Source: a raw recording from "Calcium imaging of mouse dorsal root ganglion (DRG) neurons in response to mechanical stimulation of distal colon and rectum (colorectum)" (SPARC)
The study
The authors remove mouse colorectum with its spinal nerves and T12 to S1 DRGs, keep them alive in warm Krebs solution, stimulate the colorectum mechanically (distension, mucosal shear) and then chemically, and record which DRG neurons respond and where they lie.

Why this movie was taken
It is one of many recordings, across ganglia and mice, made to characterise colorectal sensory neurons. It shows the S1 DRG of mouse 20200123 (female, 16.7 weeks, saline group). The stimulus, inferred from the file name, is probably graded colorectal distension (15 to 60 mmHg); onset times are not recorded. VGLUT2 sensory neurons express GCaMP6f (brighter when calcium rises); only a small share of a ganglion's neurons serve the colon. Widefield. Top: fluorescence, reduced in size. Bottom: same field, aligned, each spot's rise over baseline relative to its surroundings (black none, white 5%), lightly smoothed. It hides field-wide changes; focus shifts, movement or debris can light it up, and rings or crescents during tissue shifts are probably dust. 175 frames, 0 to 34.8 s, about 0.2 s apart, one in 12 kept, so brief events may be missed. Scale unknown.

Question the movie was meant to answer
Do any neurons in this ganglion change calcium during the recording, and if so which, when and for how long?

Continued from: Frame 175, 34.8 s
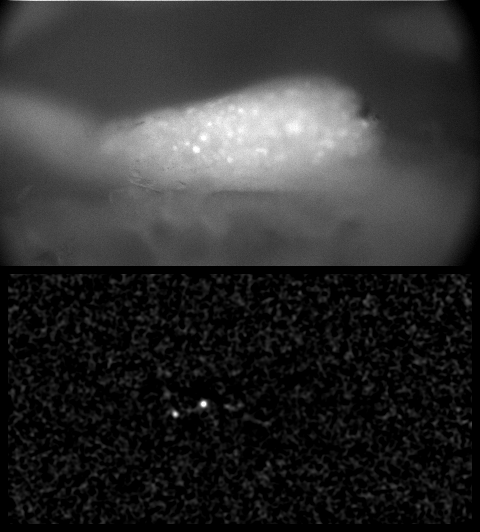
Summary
Sensory neurons in the S1 ganglion carry spikes from peripheral endings towards the spinal cord. When spikes invade the soma, calcium channels open and GCaMP6f brightens; pumps and organelles then restore the resting level. Apart from a few small pulses, the ganglion was silent until it was pulled sideways at 4.2 to 4.4 s. It was displaced and held four times, at about 4.3 to 9.0, 10.6 to 15.4, 17.1 to 22.0 and 23.6 to 28.4 s, farther each time up to the third. A volley of calcium entry in a small cluster toward the tapered end followed each pull within about 0.4 s. One broader soma kept to this timetable, peaking early and fading under each hold, as an adapting stretch-sensitive afferent would. Others did not: a small neuron beside the brightest resting soma fired in five bouts (4.5 to 9.8, 10.8 to 21.2, 22.4 to 25.6, 27 to 28.6 and 33 s to the end), through two rest periods and after the last release. A far-side neuron gave brief pulses about every 1 to 1.5 s from 11 s on, adding up to stronger signals near 22 and 31 s. Another rose with the fourth volley and stayed at the map's ceiling from 25.6 to 34.8 s.

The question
Yes: about seven clustered neurons change calcium, five clearly and two weakly, at the times given above. The frame at 0.0 s shows no filled soma, 11.0 s the second volley just after the ganglion's second jump, 17.2 s the small neuron still firing after a rest period, 24.2 s the fourth volley, and 34.8 s two strong cells active with the ganglion at rest. The four holds of about 5 s match published 5 s steps of 15 to 60 mmHg in this preparation (PMC6513768). A second distension recording of this ganglion shows the same four held shifts, while its shear recording shows none. The stimulus times are therefore probably known, but no pressure trace confirms them. The map's ceiling hides peaks, weak cells remain uncertain during the jumps, and two durations are cut off by the end.

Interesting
1. Each volley starts as the ganglion is pulled. Distension exciting endings in the colorectum is the simplest cause, but tension on the ganglion could excite somata directly; in injured ganglia, vessel movement can trigger firing through Piezo2 (PMC12140901). The timing is secure, the route is not. Log the pressure, hold the ganglion still, and compare distension with a bare tug on the nerve.

2. Three neurons fire without stretch. The far-side cell also pulses before any stimulus in the second distension recording, so its activity is probably ongoing; the small neuron and the late, strong one look more like afterdischarge. Apparent swaps between the cells flanking the brightest soma are probably coincidence, since the far-side cell pulses throughout. I am confident the firing is uncoupled from the pulls, unsure why. Block conduction in the nerve to tell peripheral from somatic origin, and record longer before and after.

3. One cell joins only at the fourth, presumably strongest step, as a high-threshold afferent might; previous activity could also have sensitised it. The sites of the broader soma and the small neuron also brighten as shear begins in another recording, although the published S1 sample contained no cells responding to both stimuli (PMC6513768). The flow may simply have stretched the wall. Randomise the pressures, and measure pressure during flow.

